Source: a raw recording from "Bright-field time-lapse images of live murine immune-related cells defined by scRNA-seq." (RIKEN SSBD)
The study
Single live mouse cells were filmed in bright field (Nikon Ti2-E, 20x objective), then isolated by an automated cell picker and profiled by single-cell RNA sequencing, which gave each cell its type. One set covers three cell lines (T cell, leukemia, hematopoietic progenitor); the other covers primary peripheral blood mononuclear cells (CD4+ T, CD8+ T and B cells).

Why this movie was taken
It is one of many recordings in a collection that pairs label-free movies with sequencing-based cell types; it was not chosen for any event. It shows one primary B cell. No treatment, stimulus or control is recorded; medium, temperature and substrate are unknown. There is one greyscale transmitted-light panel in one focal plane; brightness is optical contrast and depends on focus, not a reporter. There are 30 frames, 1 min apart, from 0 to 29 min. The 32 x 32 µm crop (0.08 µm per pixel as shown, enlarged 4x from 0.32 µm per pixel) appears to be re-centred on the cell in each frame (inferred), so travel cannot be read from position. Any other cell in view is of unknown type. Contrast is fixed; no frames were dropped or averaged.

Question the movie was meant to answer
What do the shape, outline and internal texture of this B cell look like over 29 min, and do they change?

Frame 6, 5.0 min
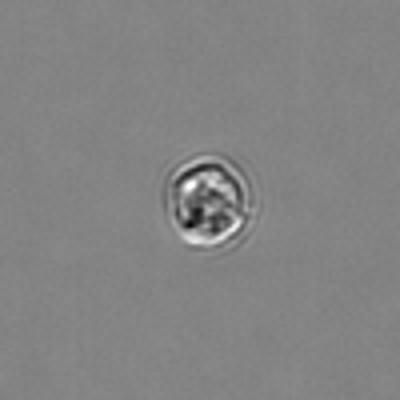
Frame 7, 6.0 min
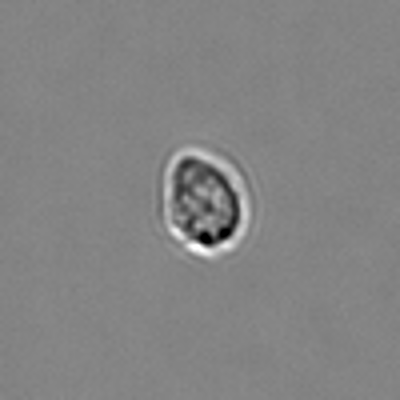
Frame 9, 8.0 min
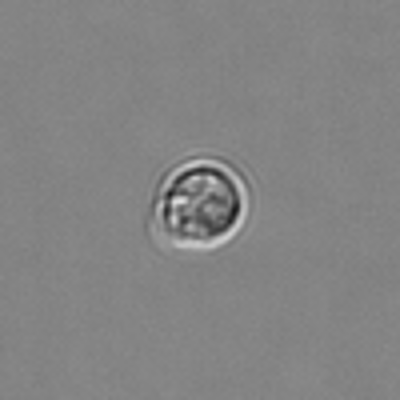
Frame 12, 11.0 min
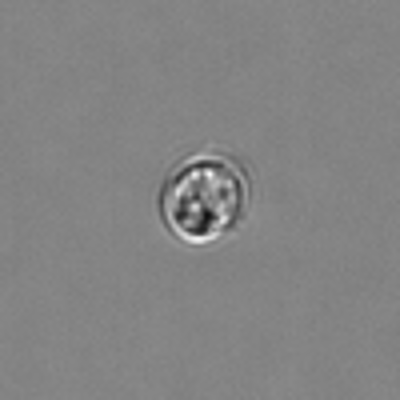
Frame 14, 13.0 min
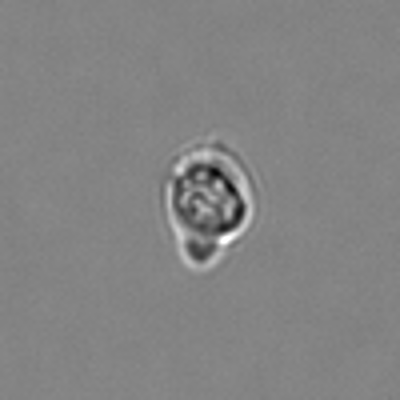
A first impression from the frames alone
Three out-and-back excursions in different directions around one home place. The notes measure three trips of about 6-7 µm (5-8, 12-15 and 17-21 min), each ending within 2 µm of its start. Two ended with a 6.6-7.3 µm return in the same minute that the cell rounded. The first trip ran with the narrow, thread-bearing end trailing. The second ran away from the bulb, roughly opposite to the first, and the third was oblique to both. Steady one-way flow should not produce opposed departures, so a tether with elastic recoil, reversals of crawling, or stage repositioning between frames fit better. A blood B cell making short trips around a tether would be unusual and is not in the background. The weak point is that the grain may be fixed to the camera rather than the substrate; stage error would then look like travel.

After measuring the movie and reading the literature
B cell makes short trips, returns home
One mouse blood B cell moved most of a cell width away from a resting area and came back three times in 29 minutes, looking larger at the far point of each trip; what drives the trips, and whether a tether pulls the cell back, is untested.

What is untested comes first. The uncropped field, faster imaging and any adhesion marker are unavailable, so neither the cause of the motion nor a tether could be tested, and stage error is not fully excluded.

What is seen: one small mouse blood B cell makes three of three claimed out-and-back trips, at 5-8, 12-15 and 17-21 min, with peaks about 6-7 µm from their starts. Over 29 minutes it covers about 68 µm yet ends about 2.4 µm from its origin. Random-direction tracks with the same steps are this compact in 0.06% of cases, and tracks with the same steps in shuffled order in 1%. The excursion count is unusual at a 5 µm threshold (3 against about 0.3 expected), but not at every threshold: at 4 µm with a loose 3 µm return P is 0.12, and at 6 µm only one trip counts by centroid. Home is an area about 2 µm in radius.

Could cropping have made this? The crop follows the cell, so travel had to be rebuilt from background grain. That works to a fraction of a pixel, and centring error is far too small. But the grain belongs to the camera: offsets are whole pixels and stripes and blobs move together. Stage motion would look the same. The fourfold enlargement and fixed contrast cannot create shifts; no frames were averaged.

For the cell as mover: its footprint at each of three peaks exceeds every near-home frame, at six segmentation settings, and quiet cells on two other plates jitter by only 1-2.5 µm per minute. Against: all trips lie near the image y axis, no other plate 1 movie exists, and a joint focus change could enlarge the outline.

For a held rear: the longest protrusion points home in three to four of six far frames, more than time-shifted shapes give. Against: those frames come from three trips, the tail points away at 14 min and sideways at 18 min, and the outline is clear of home with no bridge at all three peaks. Returns of up to 7 µm per minute are within crawling speeds here and need no spring. Weakly held, repolarising crawling is therefore preferred, by inference.

None of five other movies shows it, so it is one of four B cells.

The nearest opened paper, PMC9763939, reports lymphoma B lines oscillating around the same spot under agarose. What is left as new is a single primary-cell example with counted trips. No source paper could be read.

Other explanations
1. Anchored tether with elastic recoil, about 15%. For: tips at 6, 7, 13 and 19 min lie within about 2 µm of home; two returns finish within one frame. Against: at 7, 14 and 19 min (3 of 3 peaks) the outline is 1.25-2.0 µm clear of home with no visible bridge; the tip moves with the body between 6 and 7 min; the tail points away at 14 min. A thread below resolution is not excluded and was not searched for, because the halo fills the gap.

2. Stage repositioning, alone or with a focus change, about 15%. For: grain is camera-fixed; 3 of 3 trips lie within about 30° of the image y axis; no plate 1 control; a simultaneous focus change could enlarge the apparent footprint. Against: xy error alone cannot enlarge the cell; interior brightness does not track distance (rho -0.23, P=0.22, a weak focus test); near-stationary cells on two other plates bound jitter at about 1 µm median, 2-2.5 µm maximum per minute. A search for a second, dish-fixed texture was negative; in a positive control an injected texture of sd 0.5 grey levels was recovered in 29 of 29 steps, but only 4 of 29 at sd 0.3. So either the stage hardly moved or the dish has no texture stronger than about 0.5; it does not decide between these.

3. Flow on a loosely attached cell, about 5%. plate8_26 shows a drifting round cell, but steady flow cannot give opposed departures.

4. Crop-centring error: excluded. The cell stays within 2.5 px of crop centre while the grain shifts by up to about 22 px.

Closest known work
PMC9763939 (opened; supplementary movies not seen). Human mantle-cell lymphoma B lines MAVER-1 and MINO show 'highly dynamic protrusive activity, causing them to oscillate around the same spot', with long track length and little net displacement; medium shear is named as an artefact for low-adhesion B cells. Same: B-lineage cell, oscillation about one spot, long path with little net travel. Differs: malignant human lines, confined under agarose, nucleus tracked or imaged every 2 s. Left as new: one primary mouse blood B cell, trips of about 6 µm counted (3 in 29 min), and a larger footprint at each peak.

PMC5647329 (abstract only): lung T cells switch between confined and straight migration.
PMC2276041 (abstract only): T cells in matrix with rapid directional oscillations.

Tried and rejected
- Least-squares tracks for the strongly moving movies had bad long-lag pairs; replaced by adjacent-frame chaining, all links with peak ratio >=1.3.
- Matching grain between movies to prove sensor pattern found no convincing overlap; uninformative.
- Search for dish-fixed texture: negative, sensitivity now calibrated.
- Aspect ratio and solidity do not track distance, so 'rounds on return' is not a general rule.
- Excursion significance fails at some thresholds.
- High-gain view saturated.
- Faint-thread search not attempted (halo).

